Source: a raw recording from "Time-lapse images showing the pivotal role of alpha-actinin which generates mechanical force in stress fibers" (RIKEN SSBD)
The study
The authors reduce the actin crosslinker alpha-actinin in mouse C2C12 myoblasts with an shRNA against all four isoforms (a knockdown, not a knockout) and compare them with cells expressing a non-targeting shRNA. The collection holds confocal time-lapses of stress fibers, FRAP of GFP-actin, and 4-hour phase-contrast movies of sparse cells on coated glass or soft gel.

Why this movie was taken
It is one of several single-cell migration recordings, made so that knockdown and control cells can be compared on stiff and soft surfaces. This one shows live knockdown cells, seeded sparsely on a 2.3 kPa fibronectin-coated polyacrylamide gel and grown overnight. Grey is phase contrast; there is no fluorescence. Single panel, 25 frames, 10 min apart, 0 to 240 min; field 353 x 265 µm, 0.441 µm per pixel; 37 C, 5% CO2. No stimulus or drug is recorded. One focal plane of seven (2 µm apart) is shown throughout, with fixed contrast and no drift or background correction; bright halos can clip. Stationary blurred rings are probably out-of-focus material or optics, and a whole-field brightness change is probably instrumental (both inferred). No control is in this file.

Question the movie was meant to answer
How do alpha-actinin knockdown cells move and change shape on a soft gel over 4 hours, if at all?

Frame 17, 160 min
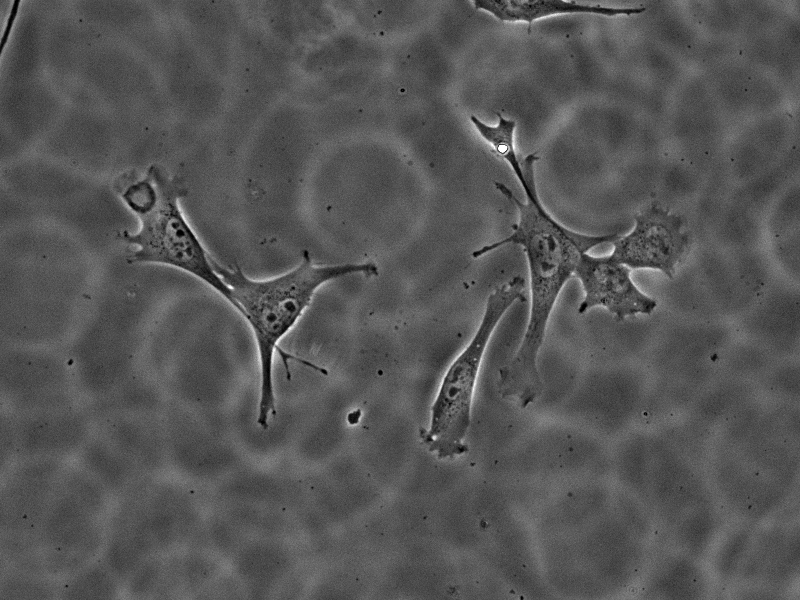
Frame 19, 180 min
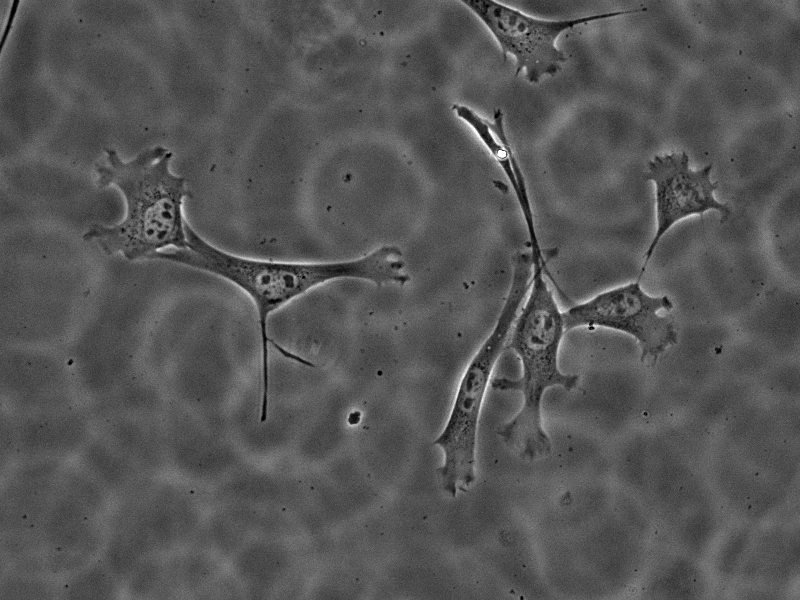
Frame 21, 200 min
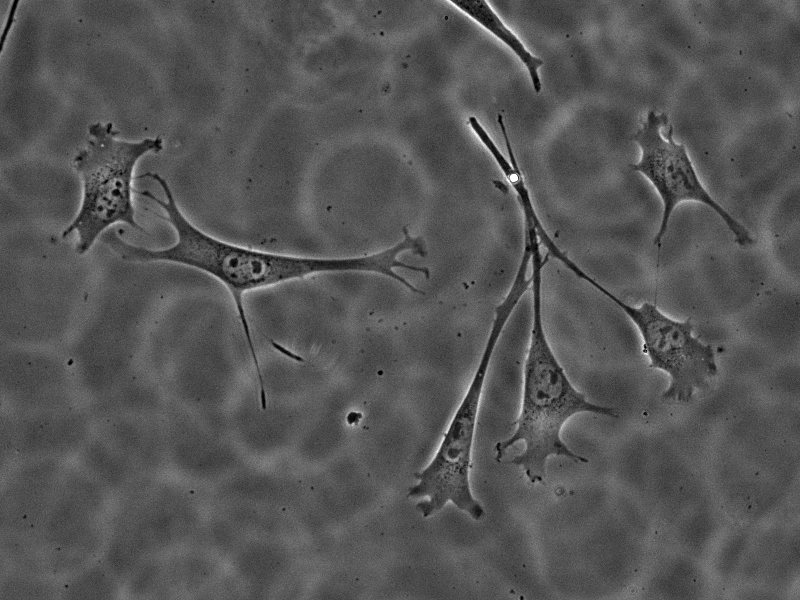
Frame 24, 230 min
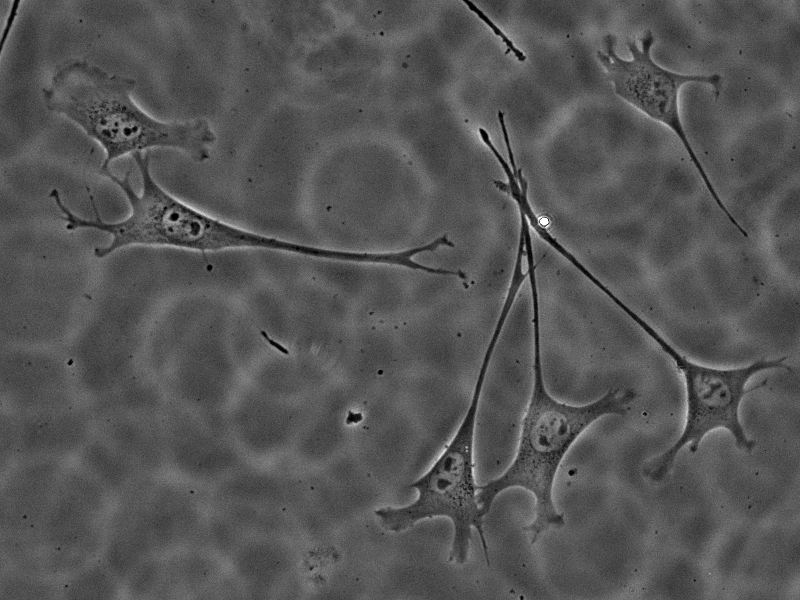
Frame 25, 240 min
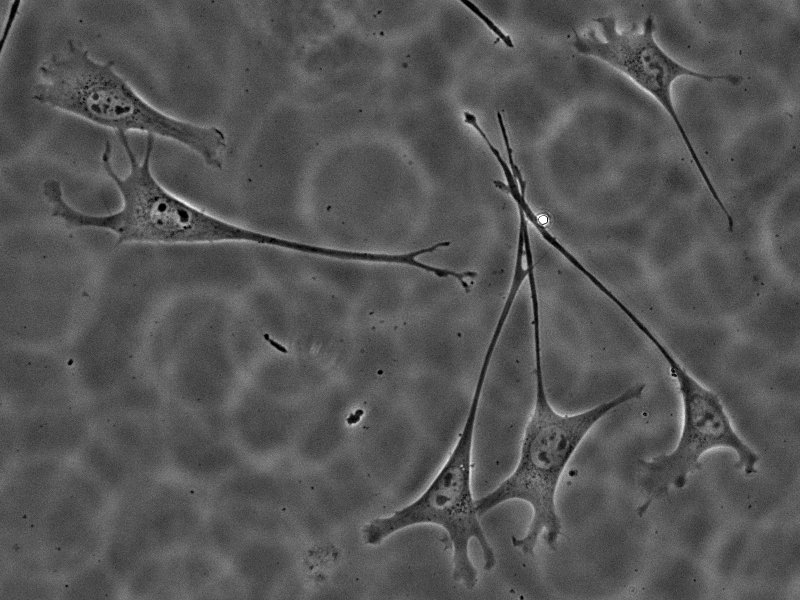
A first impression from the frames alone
A particle parked for about 3 h is carried roughly 33 µm along the tail, then stops. Frames: the particle stays nearly fixed from 0 to 180 min, even while the process retracts past it at 120-140 min. It then moves along the process toward the newest daughter's body: about 2 µm (180-190), 9 µm (190-200), 20 µm (200-210) and 4 µm (210-220 min), and is still afterwards. In its fastest interval it covers more than the nucleus (about 15 µm) and far more than the slipping tail tip. A marker on a passively stretched tail should move by an amount between tip and body, so simple stretching does not easily explain it. Inference: it was captured by the tail surface and transported, or pulled by another overlapping process, or released from the gel by a snapping segment. The notes do not discuss it.

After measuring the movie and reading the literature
A stuck speck towed along with a tail
In one movie, a speck touching a myoblast's long tail stayed put for three hours, then moved about 34 micrometres in 30 minutes while staying at a nearly constant distance from the departing cell's nucleus, which fits towing but does not prove it.

A myoblast on soft gel keeps a long trailing process, and a bright speck sits against it. The cell divides, the process shortens past the speck, and one daughter then walks away, drawing the old process out as its tail. The first reader saw the speck leave its place then and asked whether the tail surface had transported it.

The decisive test is to follow tail material beside the speck. I tried it, and it failed to decide: profile matching preferred a shaft movement of about 10 µm in the fastest interval, against 20.6 µm for the speck, but gave an impossible result in the next pair, and patch matches were ambiguous along the tail. Height, faster sampling and myosin inhibition could not be tested.

The movement itself is real, for one speck in one movie. It stays within 3.1 x 4.6 µm through 180 min, then steps 2.3, 9.6, 20.6 and 3.75 µm and stops. Debris fixed to the gel does not follow. Showing one focal plane could hide height but not produce this.

The argument against stretching is weaker than it looked. From 190 to 220 min the tail tip moves 10.0 µm, the speck 33.7 and the nucleus about 39.4, so the speck lies between tip and body, as a marker on a pulled tail should. Its distance to the nucleus holds at 93-99 µm in those four frames while its distance to the tip doubles. In the fastest interval its 20.6 µm exceeds the nucleus (17.5 by eye, 15.6 matched), within a plausible reading error. Nucleus centres were hand-read, and automatic matching confirmed only some of them.

I favour stick-slip towing at about 55%: the near part of the tail goes with the body and the far part stretches and thins (2.9 to 2.0 µm). Several results oppose it. Distal darkness did not fall in the fastest interval, the shaft matches mostly favour sliding, the process had earlier slid past the speck, the speck lagged the nucleus by about 8 µm per interval just before, and it stopped while the tail trace still lengthened. Attachment, release and force source are untested.

None of five other movies shows the same event clearly; one knockdown movie has a loosely similar 23.8 µm jump. No control had a parked particle on a tail, so nothing can be said about alpha-actinin. The record does not mention it, and the primary paper was not found. Cell-ward surface transport on retraction fibres, near 2 µm/min and stopped by blebbistatin, is established for small particles. Only the setting is new here.

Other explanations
1. Surface transport relative to the shaft by actin-flow coupling: 20%. For: shaft matches mostly below 20.6 µm; distal darkness unchanged; process slid past the particle earlier; mean rate about 1.1 µm/min (33.7 µm in 30 min) in the published range. Against: starts with tail tightening and keeps a near-constant nucleus distance in frames 20-23.
2. Elastic recoil of a local segment after an adhesion snapped: 15%. For: most motion in one interval, nominally faster than the nucleus; stops afterwards. Against: particle-nucleus distance shortens only 2.6 µm then, within reading error; no shaft fiducial shows recoil.
3. Pull by another overlapping tail: 7%. Against: the middle tail's tip did not move in 21-22 (match (-1,-1) px) and the particle ended beside the right-hand branch; overlap prevents exclusion.
4. Free particle, drift or processing artefact: 3%. Against: still debris, repeated contact with the tail.

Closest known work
Nearest opened: PMC2518865 (passages). Particles bound to HeLa filopodia and retraction fibres are carried on the outside toward the cell body at 2.2 ± 0.8 µm/min, matching actin retrograde flow and stopped by blebbistatin. Same: directed cell-ward motion along a process, rate of the same order. Different: tiny receptor-bound particles, seconds resolution, measured actin flow; here one micrometre-sized speck on a retracting myoblast tail. What is left as new is only this setting, one event, with no new mechanism shown. PMC5299216 (abstract opening only): lamellipodial beads moved rearward with actin turnover. PMC11347286 (passages): same cell system, no tail particles in passages read. No search was directed at debris towed by tails alone.

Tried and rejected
Template tracking lost the particle. Shaft fiducials by 2D matching and width/darkness profiles were not decisive, though most values lie below the particle's step; they are reported as evidence against. Arc-length traces used hand-chosen ends; straight distances were preferred. Nucleus matching agreed with hand reading in 1 of 3 intervals from frame 20 on (21-22), and in 19-20. Automatic blob linking mixed particles; its 32.6 µm in KD 0204_3 and 21.9 µm in NT 0204_4 were not used. In a check the frame 20 match is a wrong jump. Nuclei were not measured in frames 24-25, and height was not tested.

